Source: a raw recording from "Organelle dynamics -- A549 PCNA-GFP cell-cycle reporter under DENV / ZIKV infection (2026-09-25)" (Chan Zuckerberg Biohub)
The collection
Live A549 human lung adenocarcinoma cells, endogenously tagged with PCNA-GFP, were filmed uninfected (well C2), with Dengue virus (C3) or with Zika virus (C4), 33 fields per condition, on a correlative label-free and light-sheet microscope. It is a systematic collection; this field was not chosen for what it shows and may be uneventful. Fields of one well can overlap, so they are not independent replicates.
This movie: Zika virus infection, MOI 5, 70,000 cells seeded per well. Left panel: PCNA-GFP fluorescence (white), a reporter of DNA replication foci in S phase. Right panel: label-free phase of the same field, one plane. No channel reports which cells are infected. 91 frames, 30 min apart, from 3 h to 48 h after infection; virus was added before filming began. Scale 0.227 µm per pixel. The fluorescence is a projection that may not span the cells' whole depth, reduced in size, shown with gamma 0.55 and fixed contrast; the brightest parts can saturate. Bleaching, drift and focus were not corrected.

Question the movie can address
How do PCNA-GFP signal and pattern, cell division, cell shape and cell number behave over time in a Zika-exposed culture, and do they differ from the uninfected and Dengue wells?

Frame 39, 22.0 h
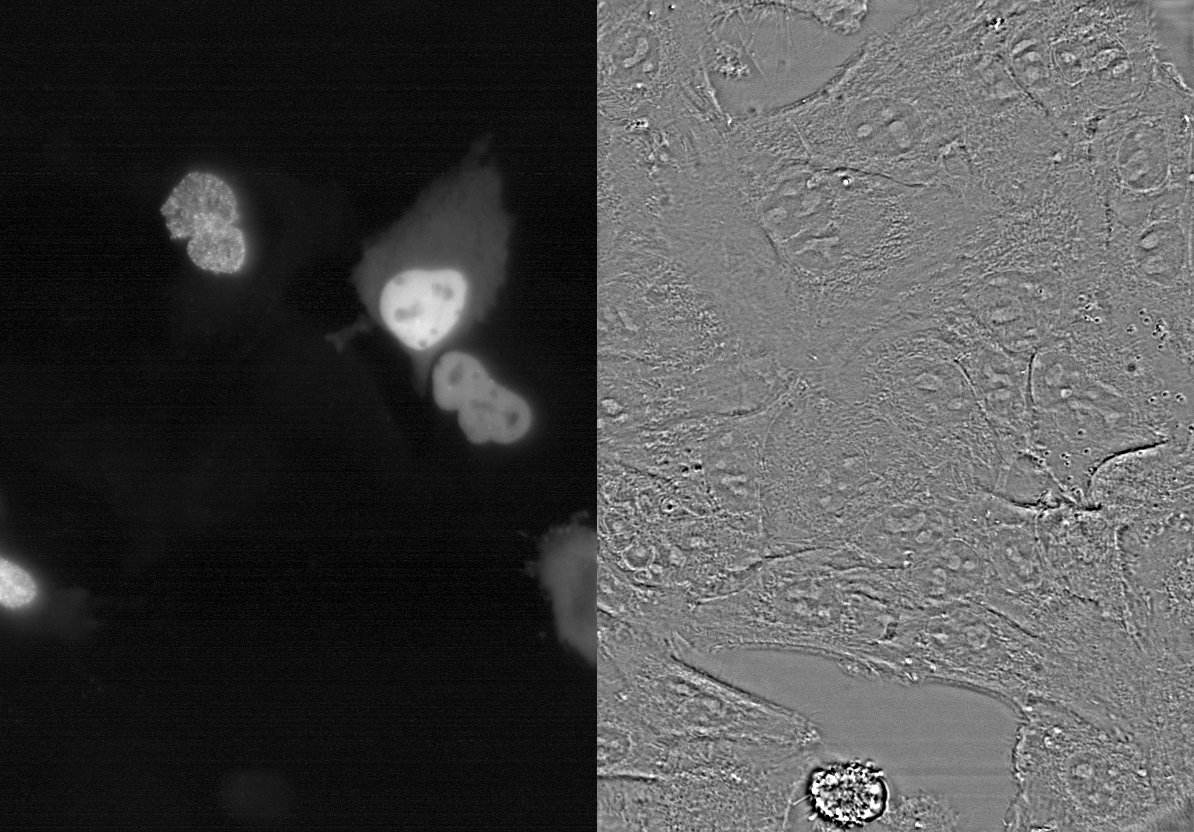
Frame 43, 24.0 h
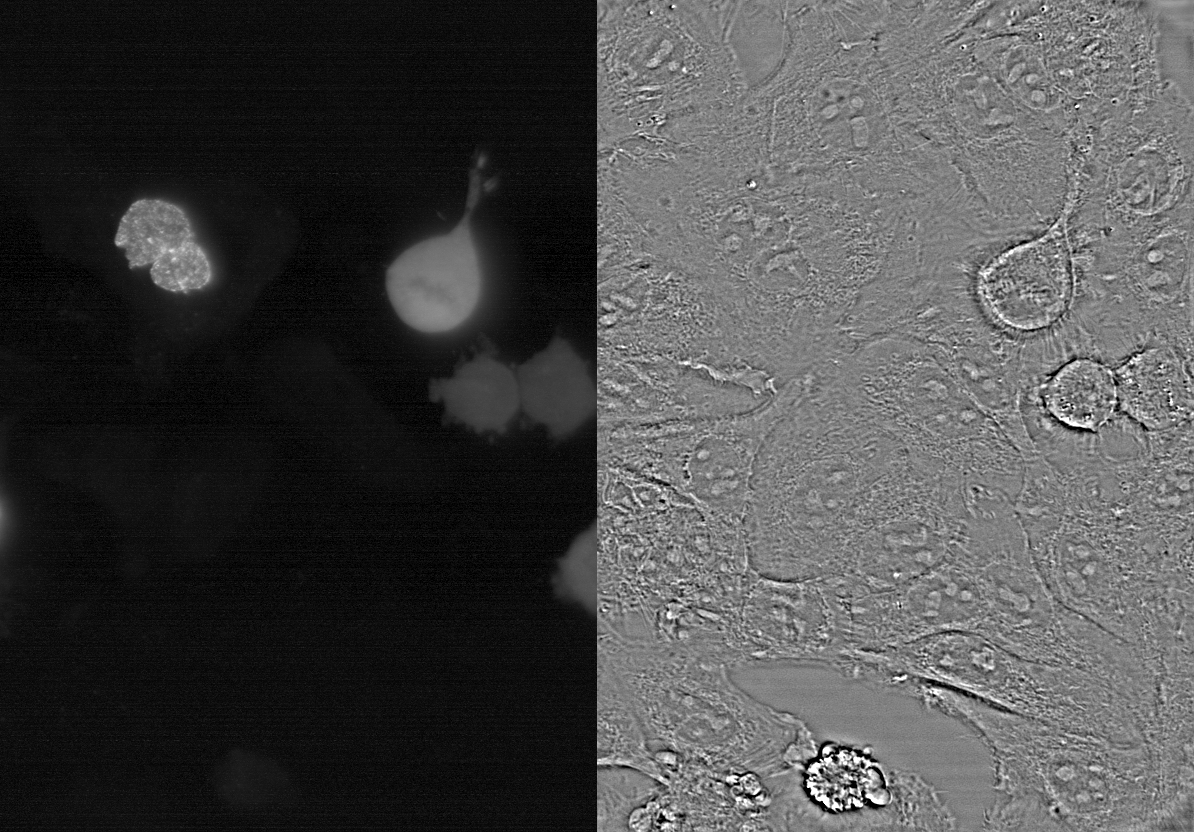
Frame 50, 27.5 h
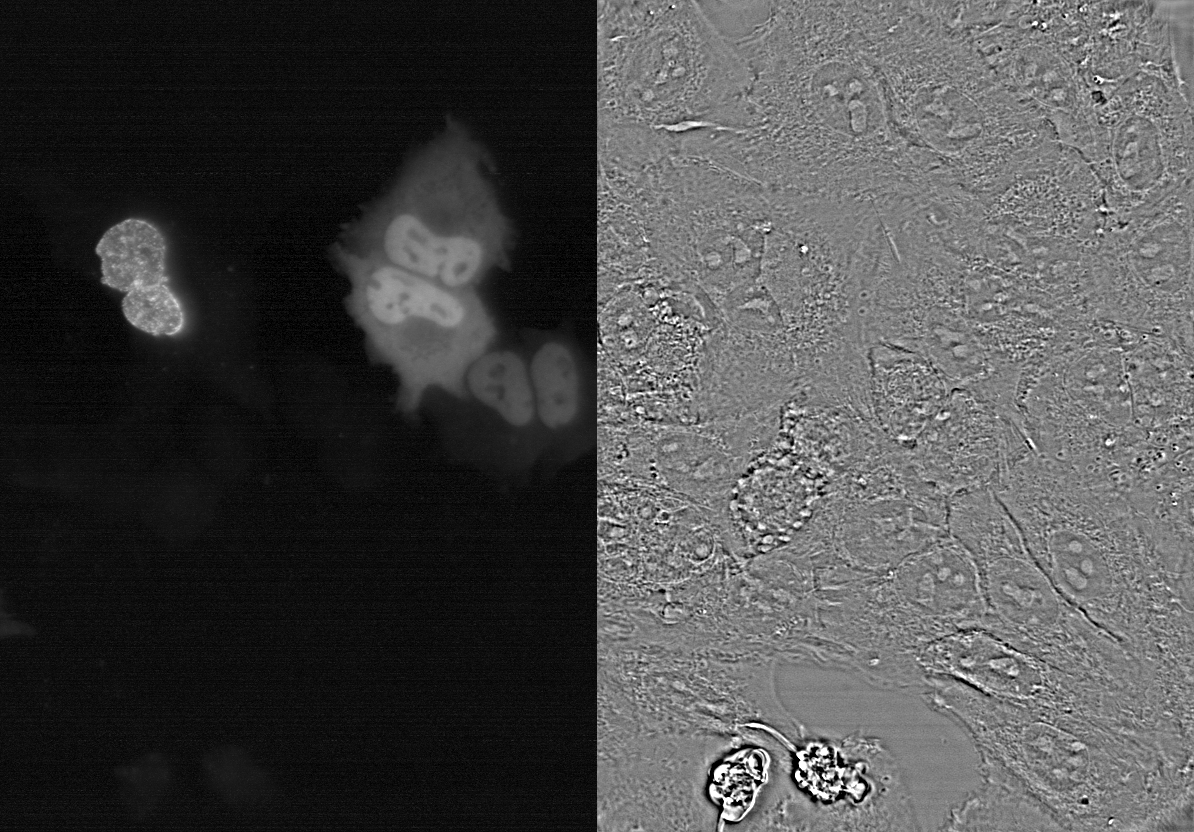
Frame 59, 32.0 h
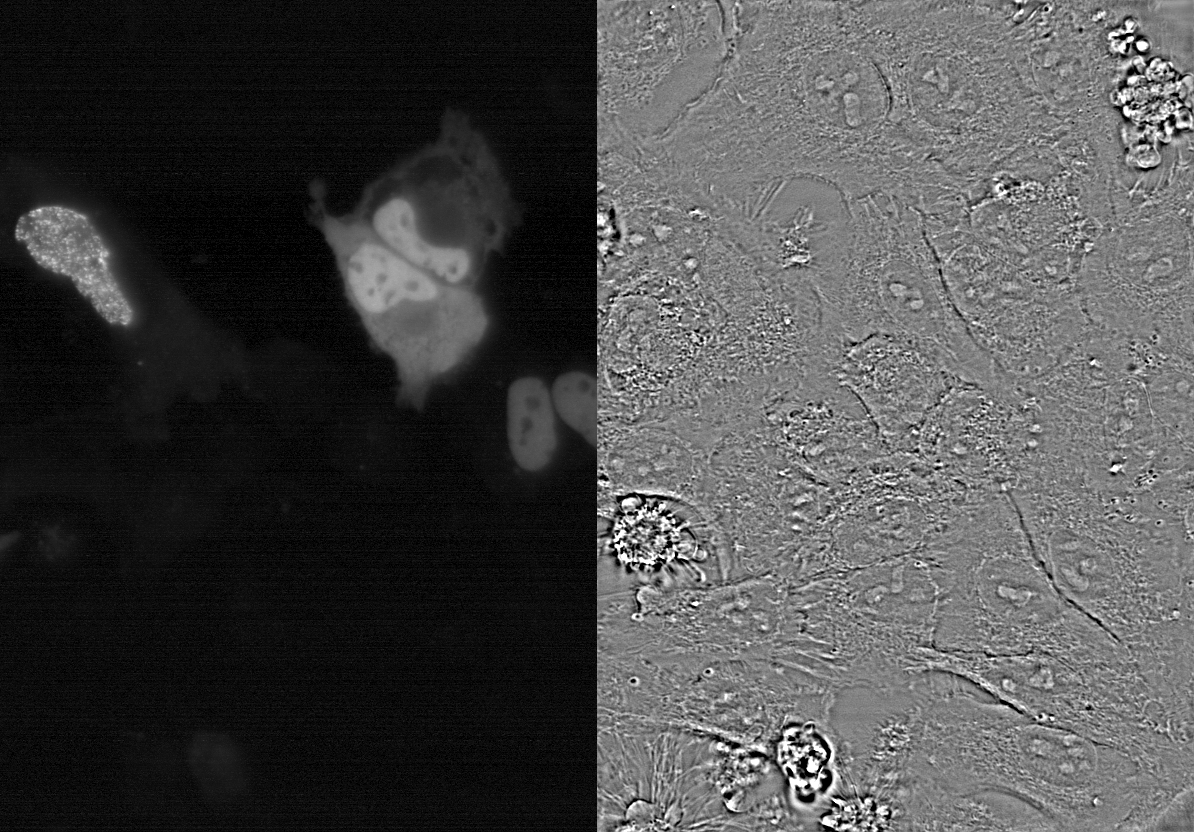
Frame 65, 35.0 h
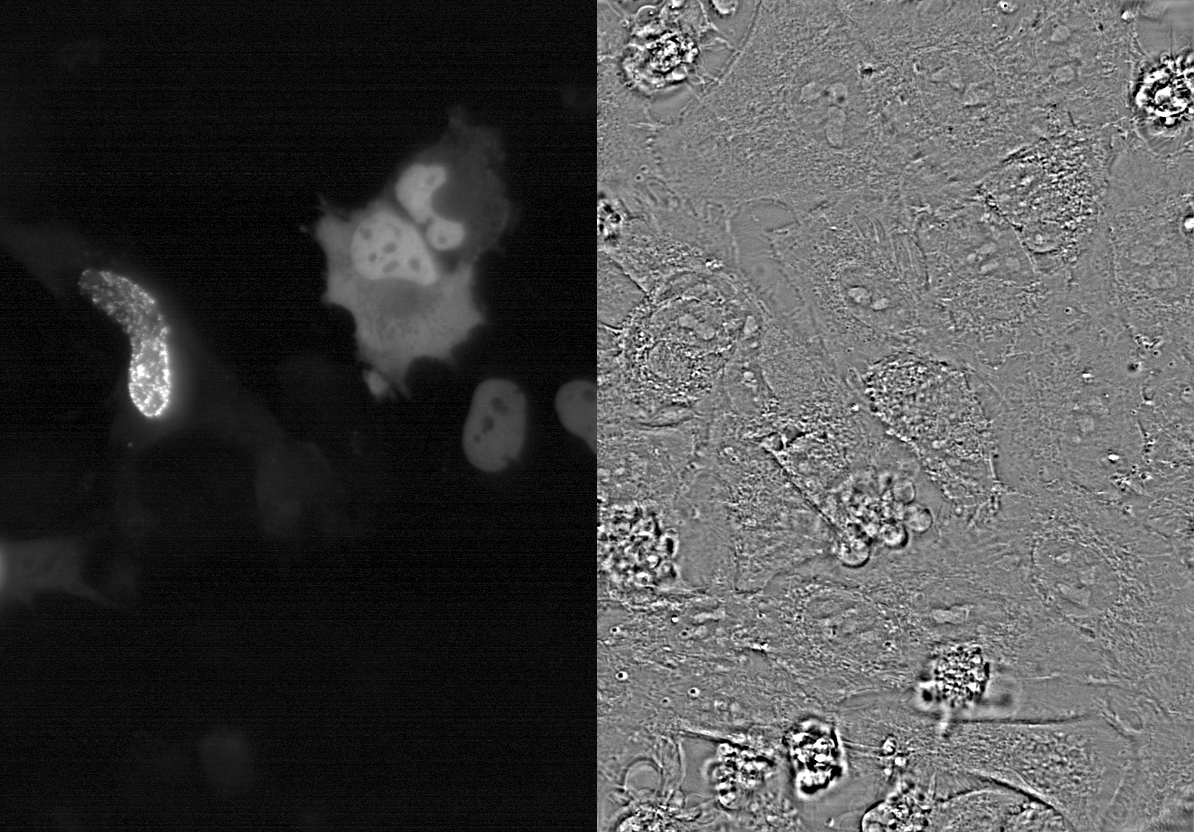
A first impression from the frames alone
Order of replication patterns looks abnormal in the 22 h S phase. Seen: PCNA goes from fine foci to a bright, nearly continuous arc along the outer rim of one lobe (about 26–31 h). It then spreads again into many bright foci across the whole nucleus (32–36 h) and never resolves into the sparse large foci that ended S phase in the lobed sister. Known: patterns normally run from dispersed, to perinuclear and perinucleolar, to few large foci, and PCNA also gathers at stalled forks and repair sites. Inference: the later foci may be stalled or repair sites, or renewed origin firing, rather than the late-S progression proposed in the notes. Nuclear compression in projection could also make foci look denser.

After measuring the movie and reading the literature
Replication patterns ran in normal order, but slowly
In one cell of a Zika-exposed culture, the DNA-copying spots moved from fine specks to the nuclear edge and then to bright spots throughout, an order also measured in eight of eight uninfected cells; the cell was slow and died before finishing.

A nucleus copying its DNA shows PCNA in spots whose layout changes through S phase. The first reader thought one dim, two-lobed nucleus did this in the wrong order, suggesting stalled forks or repair. The decisive tests of that, EdU, RPA, gamma-H2AX and three-dimensional stacks, cannot be run here; the end of S was not seen either, because the cell died.

The sequence is there. PCNA becomes focal at 13.5-14 h, outlines the nuclear edge from about 22.5 h with a brighter arc on one lobe at about 26-30 h, and grows coarser inside until 36.0 h; at 36.5 h the nucleus has collapsed. Interior contrast falls from 0.20 to 0.10, then climbs to 0.19-0.28; the rim ratio rises from 0.59 to 0.75 and falls again. The interior was never empty of foci.

What fails is that the order is abnormal. Contrast minimum, then rim maximum, then late contrast maximum occur in that order in 8 of 8 uninfected S phases (6 complete, 2 unfinished; two fields, some sisters) and in another Zika-well cell (pictures). Matching each frame to the six complete uninfected S phases, with no scaling to death, the test cell's stage climbs with time (Spearman 0.97) and stands near 0.87 at death.

Several measurements go against this. The lobed sister fails the numeric order (rim maximum one frame after contrast maximum), though its pictures show rim arcs and then whole-nucleus foci. The stage matcher does poorly on some controls (0.12-0.96) and fails on the uninfected bean nucleus; with two features the test cell scores 0.77. Contrast follows nuclear shape in frames 40-67 (-0.66), so projection of a folding nucleus probably exaggerates the late rise. It is unlikely to be all of it, because at frames 66-67 the nucleus is convex again and contrast is still above, and rim below, every value in frames 40-53.

In the literature, PMC3447815 reports diffuse, nucleolar, then peripheral stages, the last lost under replication stress; PMC5464964 reports granularity peaking at the end of S. Nothing about the order is new.

What remains is duration: about 22.5 h against 12.5-17 h in 6 completed uninfected S phases. One uninfected bean-shaped nucleus was still replicating after about 21.5 h. With one cell and no infection marker, the cause is untested. Verdict, inferred: ordinary order, slow, cut short by death, about 85% likely.

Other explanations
1. Stalled forks, repair sites or renewed origin firing add to the late foci (about 10%). For: very long S, death in S, early-like and late-like patterns are not separable by contrast alone; Zika-linked gamma-H2AX in neural progenitors (PMC9093132). Against: the same late foci in uninfected cells that then go smooth and, where followed, divide; hydroxyurea-slowed HeLa cells are reported to stay early-like without the peripheral stage (PMC3447815). Needed EdU, RPA and gamma-H2AX do not exist here.
2. Reshaping or overlap in projection: sole cause about 5%, contributor at frames 54-65 about 60%. For: solidity falls to 0.79 and contrast follows it (-0.66). Against: the change persists at frames 66-67 when the nucleus is convex, and undeformed control nuclei do the same. z-stacks not available.
3. Bleaching, focus, display: under 3%; signal rises, little saturation.
4. Slow S caused by Zika: cannot tell (about 35%); no infection marker; the bright and lobed neighbours finished by 21-22 h; an uninfected bean-shaped nucleus was about as slow.

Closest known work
Nearest: PMC3447815 (opened). Endogenous PCNA live in HeLa: diffuse foci, then nucleoli, then periphery; focus number peaks during the peripheral stage; S 7.2 h; low hydroxyurea stretches S to 16-20 h but loses the peripheral stage. Same: order up to the rim. Different: A549, longer S, and bright interior foci follow the rim here, in uninfected cells too; that paper did not see large internal late foci but says earlier GFP-PCNA studies did.
PMC5464964 (opened): endogenous mRuby-PCNA granularity grows to a maximum at the end of S. Same: the late contrast rise. Different: RPE-1, no virus.
PMC4448323 (abstract only): S sub-stages from PCNA pattern.
PMC9093132 (opened): Zika raises gamma-H2AX and causes mitotic catastrophe in neural progenitors; no live PCNA order.
Left as new: nothing about order; only one slow S phase ending in death.

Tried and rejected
First segmentation gave no output; replaced in a check. Focus counts do not separate stages (flat in all cells). The fraction-of-S comparison in a check used search windows and scaled the test cell to its death, so it was repeated without either. The bright sister was left out: its S onset precedes its track and its rim values are noisy. A check: the later 'focal' tracks in other infected fields that I could place on the sheets look like condensed dying nuclei, so no infected-well duration statistic was made.

